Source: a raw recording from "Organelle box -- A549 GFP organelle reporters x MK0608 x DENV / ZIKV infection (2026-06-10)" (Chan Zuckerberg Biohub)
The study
Live human A549 lung adenocarcinoma cells carrying a GFP organelle marker and an mCherry virus reporter were imaged with dengue, Zika or no virus, and with MK-0608 (a chemical inhibitor of viral genome replication) or its solvent DMSO.

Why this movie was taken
It is one of 16 fields of well D2 (dengue virus plus 30 µM MK-0608), in a collection that compares organelles and reporter across infection and drug arms. With this marker, the other conditions are dengue with DMSO and uninfected with either DMSO or MK-0608. Top left: GFP-TOMM20, mitochondrial outer membrane (maximum projection, which may not span the cell depth). Top right: label-free phase, one plane. Bottom left: mCherry pAL40, dengue infection sensor; from general knowledge, such sensors are anchored in the endoplasmic reticulum and move into the nucleus when cut by the viral protease. Bottom right: merge, GFP green, mCherry magenta. Spinning-disk confocal, 0.352 µm per pixel, 4 frames at 0, 6, 12 and 18 h after the first; filming began a few hours after virus addition. Virus dose and time of drug addition are not given. Cells can move, divide or detach unseen between frames. Fixed contrast, gamma 0.7; bright parts can saturate; bleaching, drift and focus are not corrected. The field was not chosen for what it shows.

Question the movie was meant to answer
In dengue-exposed cells given MK-0608, do the distribution and brightness of the sensor, the mitochondria or the cells' appearance change over 18 h, and if so how and in which cells?

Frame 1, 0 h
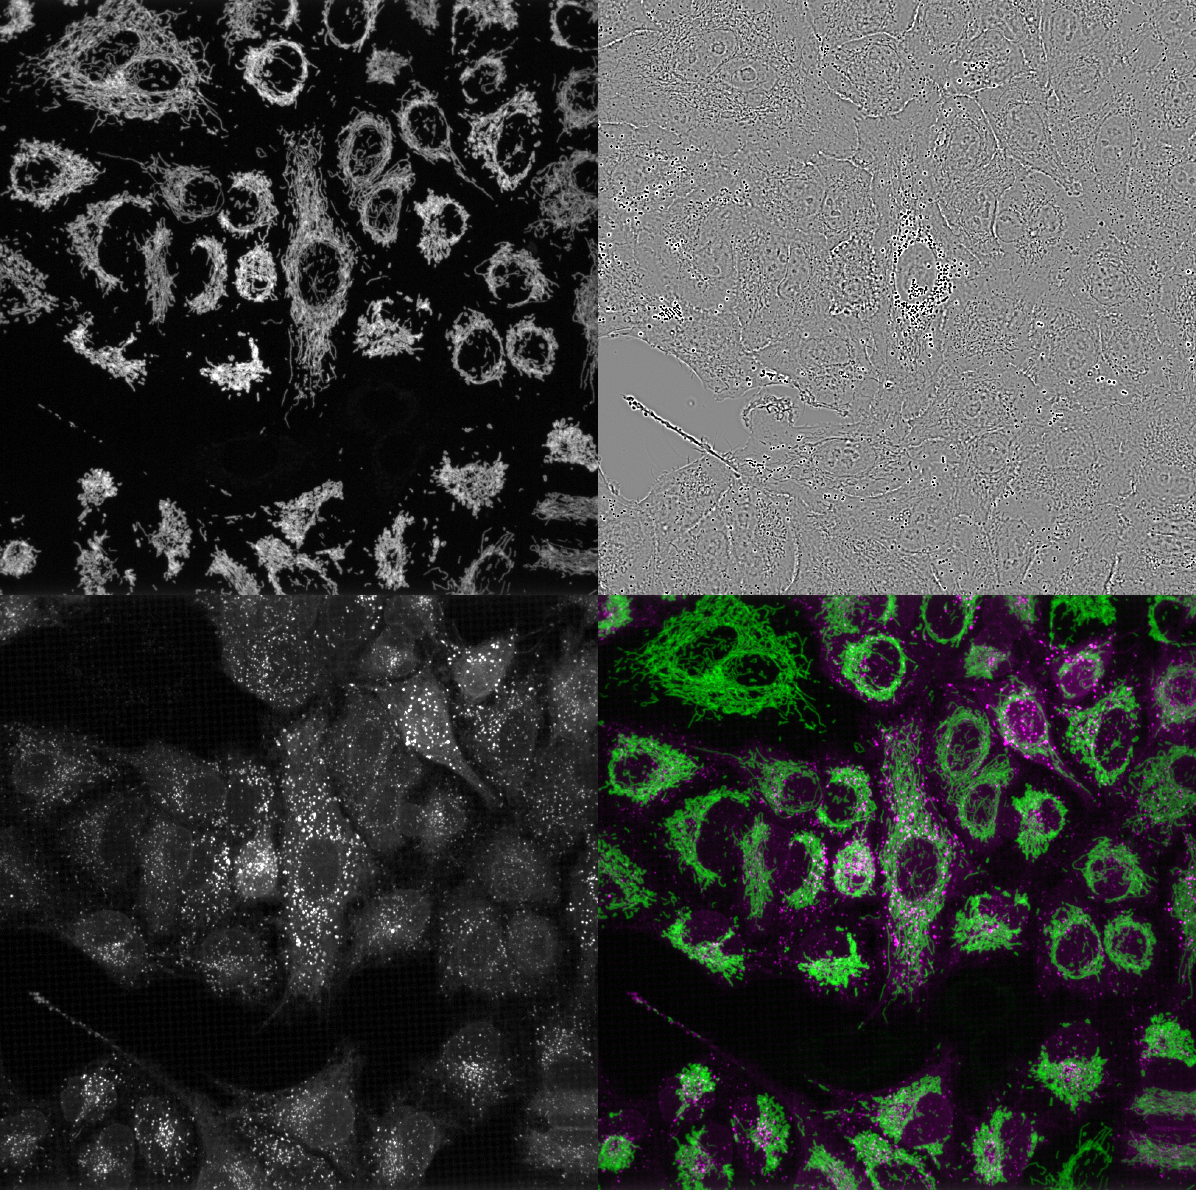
These A549 cells carry two reporters: GFP-TOMM20 outlines the mitochondrial outer membrane, and pAL40 should report dengue protease activity. Dengue enters by endocytosis, its RNA is translated at the endoplasmic reticulum (ER), and the viral protease cuts the polyprotein; in sensors of this type, the same protease frees mCherry to enter the nucleus. MK-0608, a nucleoside analogue, is known to block viral RNA synthesis, so little protease should accumulate if it works here. The test is whether the sensor stays out of nuclei and the mitochondria keep their form.

At this first time point most cells look uncut: the sensor is spread faintly through the cytoplasm with bright puncta, and no nucleus clearly stands out above its cytoplasm. The puncta probably mark sensor aggregates or lysosomal mCherry, which resists degradation, rather than infection; uninfected cells of this dataset carry the same puncta. Mitochondria form tubular networks around nuclei, long and aligned in the elongated central cell, shorter, brighter and more compact in others. Expression is uneven: the large cell with two apparent nuclei has bright mitochondria but almost no sensor, and several cells visible in phase lack both signals, so they cannot report infection. The layer is nearly confluent, with one cell-free gap into which a cell extends a thin process containing sensor and a few mitochondria. Refractile granules, possibly lipid droplets or vesicles, crowd the central cell.

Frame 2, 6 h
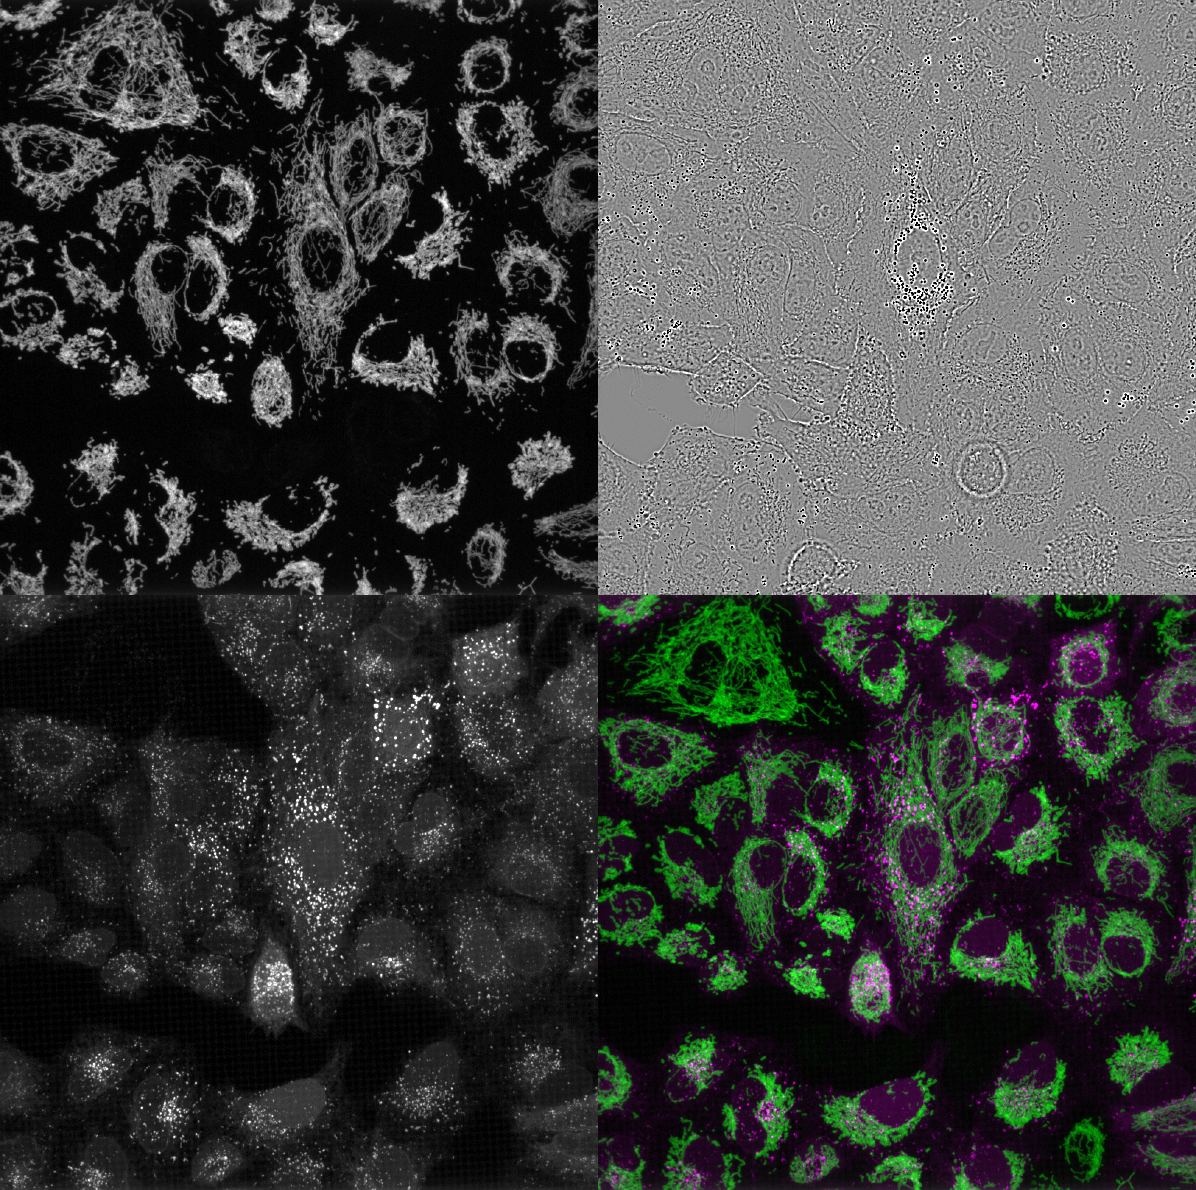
Cut sensor is probably just beginning to reach nuclei. Below the unlabelled strip, one cell's oval nucleus now stands clearly above its cytoplasm, and a cell across the strip shows a similar change. In the central cell the nucleus rises from slightly dimmer than its cytoplasm to about 1.3 times brighter, and several others are equally marginal. This would fit early protease activity: incoming dengue RNA can be translated before it is copied, so a block on RNA synthesis need not prevent all cleavage. Cell thickness or focus could produce the weakest contrasts. At the same time point, a dengue field without the drug already has about 28 sharply nuclear-positive cells, so in this field cleavage is at an earlier stage, as a partly working inhibitor would predict. The bright puncta persist and still look unrelated to cleavage.

Mitochondria show no common collapse or swelling; the binucleate and central cells keep long tubules, while others keep shorter, denser networks. Two cells have rounded up, probably for mitosis, although early detachment is possible; one lacks both reporters. The cell-free gap has narrowed and its thin process is gone, so the layer remains motile.

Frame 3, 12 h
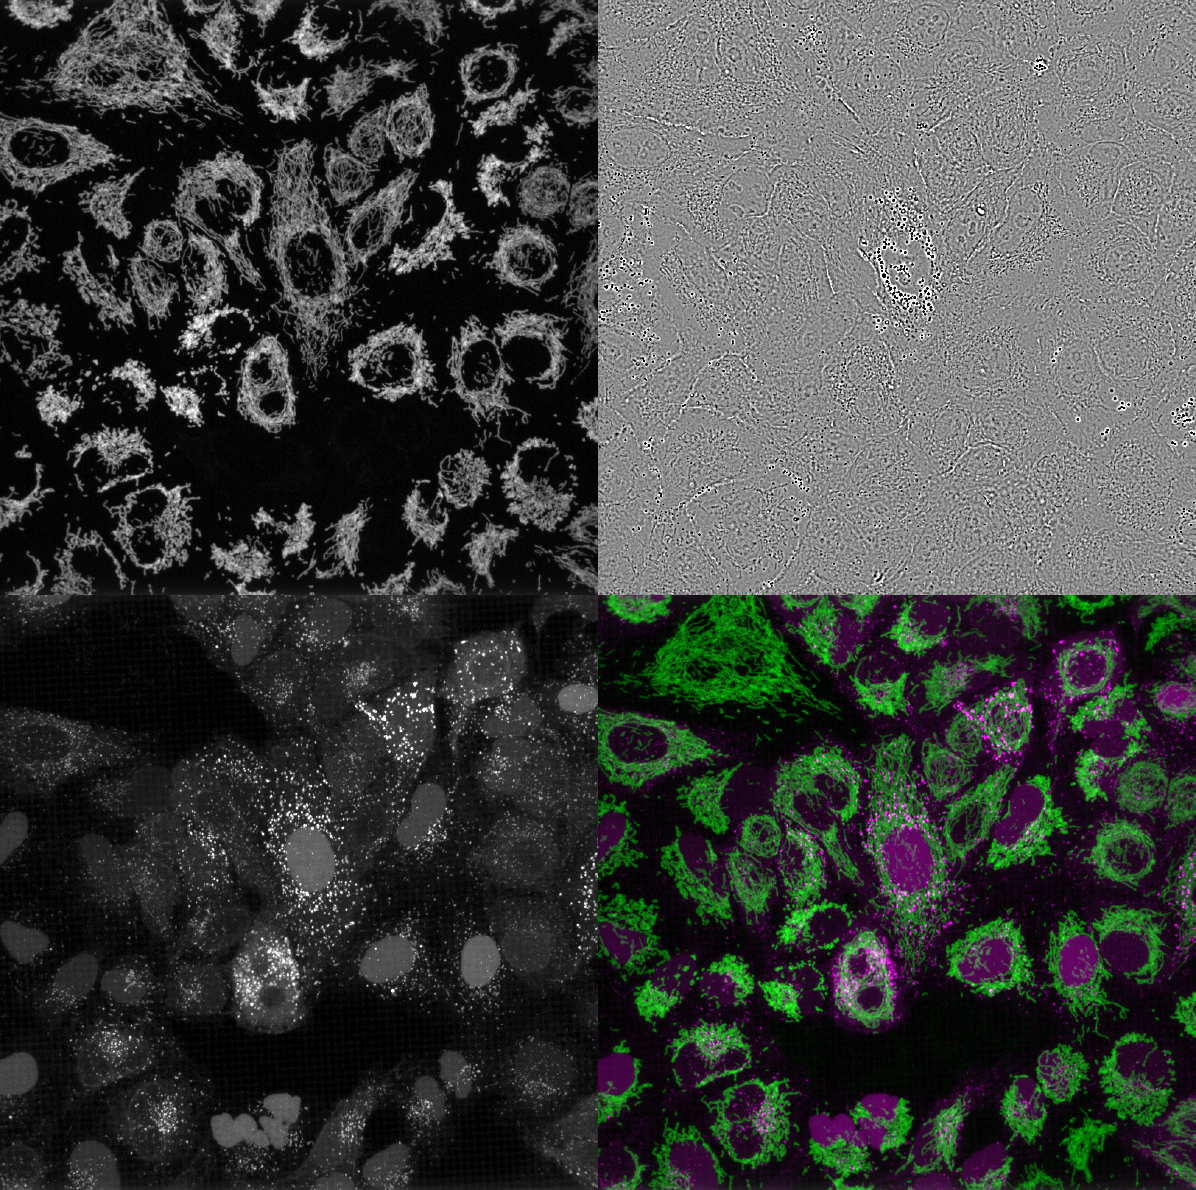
Many cells are now clearly sending mCherry into their nuclei, so cleavage has continued and released reporter has built up. About 18 nuclei are bright and sharply bounded, including those of the central cell, its elongated neighbour, two cells beside the puncta-rich cell and several near the field's margin. In the central cell the nucleus reaches about four times its cytoplasm while the cytoplasm dims, as expected if anchored sensor is cut and moved; this rules out thickness or focus as the main explanation. Uninfected fields, with or without MK-0608, show no such build-up at the same time, so dengue protease is the likely cause. MK-0608 has not kept it below detection here; late dosing, incomplete inhibition or translation of incoming RNA could explain that.

The response is uneven: the compact, puncta-rich cell beside the unlabelled strip keeps its sensor cytoplasmic, around two dark spaces that are probably nuclei.

Mitochondria remain tubular in nuclear-positive cells, including the central one, so nuclear mCherry comes without obvious collapse. Below the strip, two adjoining cells with lobed, equally bright nuclei now lie near where one cell had an oval positive nucleus at 6 h. They may be its daughters after an abnormal division, or daughters of the rounded cell nearby; early death is possible but each has an intact-looking mitochondrial network. Neither rounded cell remains visible and the gap has closed, probably by spreading, migration or division.

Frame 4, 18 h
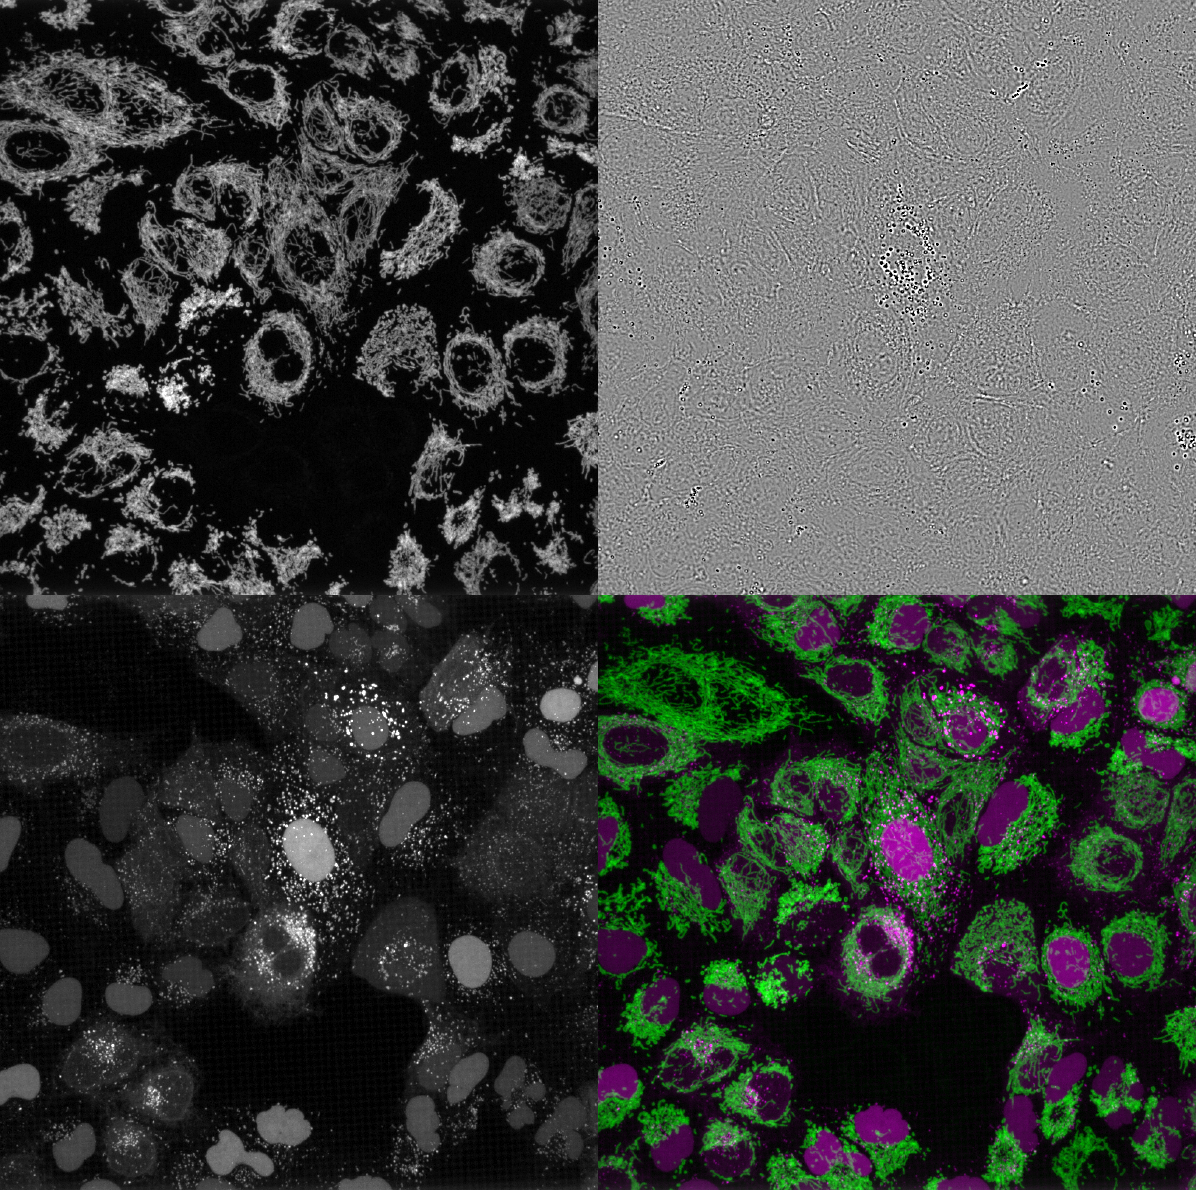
Sensor cleavage is continuing and spreading, with released mCherry building up in more nuclei: about 31 now stand out sharply, against about 18 at 12 h. The central cell's nucleus has doubled again, to roughly 13 times its cytoplasm, which has dimmed further. Uninfected fields, including those given MK-0608, still show no nuclear build-up after 18 h, which argues against slow background cleavage by host proteases and favours dengue protease. A dengue field without the drug has about 41 positive nuclei and passed this stage by 12 h, so MK-0608 may be delaying the response without preventing it.

The response stays uneven. The puncta-rich cell beside the strip still excludes sensor from two nuclei. Next to it, where a nucleus was bright at 12 h, a flat cell now holds diffuse sensor: either the signal redistributed, perhaps through division or nuclear leakage, or another cell moved in.

Strongly nuclear-positive cells, including the central one, keep tubular mitochondria. A few cells beside the puncta-rich cell have bright, clumped, partly fragmented mitochondria, but cells in this area were equally bright and compact at 0 h and similar ones occur in uninfected fields, so this probably reflects cell-to-cell variation rather than new stress. The lobed nuclei below the strip persist in two separate cells, favouring abnormal mitosis over early death.

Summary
These A549 cells probably carry mCherry tethered at the ER until a protease releases it to the nucleus, while GFP-TOMM20 follows mitochondria. Dengue can make protease from incoming RNA, but abundant protease normally requires the genome copying that MK-0608 should block. At 0 h most cells held faint cytoplasmic sensor with bright puncta. By 6 h nuclear signal was weak and limited to a few cells. By 12 h about 18 nuclei were bright and sharply bounded, and by 18 h about 31. In the central cell, nuclear signal went from about 0.9 to 1.3, 4 and 13 times the cytoplasmic signal as the cytoplasm dimmed, consistent with progressive cleavage and import. Some cells kept mainly cytoplasmic sensor, and others expressed too little to report. Mitochondria stayed largely tubular or networked, including in strongly nuclear-positive cells. Meanwhile the layer remained active: two cells had rounded up at 6 h, and spreading, migration or division closed the cell-free gap by 12 h.

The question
Yes for the sensor: it moves into nuclei in many, but not all, expressing cells, weakly at 6 h and clearly at 12 and 18 h. A second field of this well behaves alike. Three uninfected fields, two with MK-0608, show no nuclear build-up, so the shift follows dengue exposure rather than the drug or imaging. In a uranium-free comparison of arms, a dengue field with DMSO had about 28 clear nuclei at 6 h and 43 at 12 h, against 2 to 5 and 18 to 29 in the two MK-0608 fields. The drug therefore probably delays protease build-up by several hours without preventing it, but with one well per arm and one DMSO field this is suggestive only. Mitochondria show no common change in form or brightness, and bright, compact ones also occur at 0 h and in uninfected cells. Phase shows gap closure and transient rounding, without widespread death.

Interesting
1. MK-0608 appears to shift the response later. In other cells a similar sensor begins to enter nuclei about 8 h after dengue infection (PMC9640912), and the same compound inhibits flaviviruses with half-maximal effect at 5 to 15 µM (PMC4862633), so 30 µM may leave residual replication. Confidence is moderate. A dose series with viral RNA measurements, across replicate wells, would test it.

2. Two adjoining cells with equally bright, lobed nuclei appear below the unlabelled strip at 12 h and persist at 18 h, when some nuclei at the field's margin also look lobed. An oval positive nucleus and a rounded cell were both nearby at 6 h, so an abnormal division is plausible, with moderate confidence; descent is unproven. The dengue DMSO field has many lobed nuclei too, and some occur without virus, although filled nuclei make lobes easier to see. Imaging DNA every 10 minutes in all arms would test it.

3. The puncta-rich cell excludes sensor from two probable nuclei at 12 and 18 h despite strong expression. It may lack active protease, or its sensor may be trapped in aggregates. Confidence is high for the exclusion, low for the cause. Staining for viral protein and DNA, with a lysosome marker, would separate these.

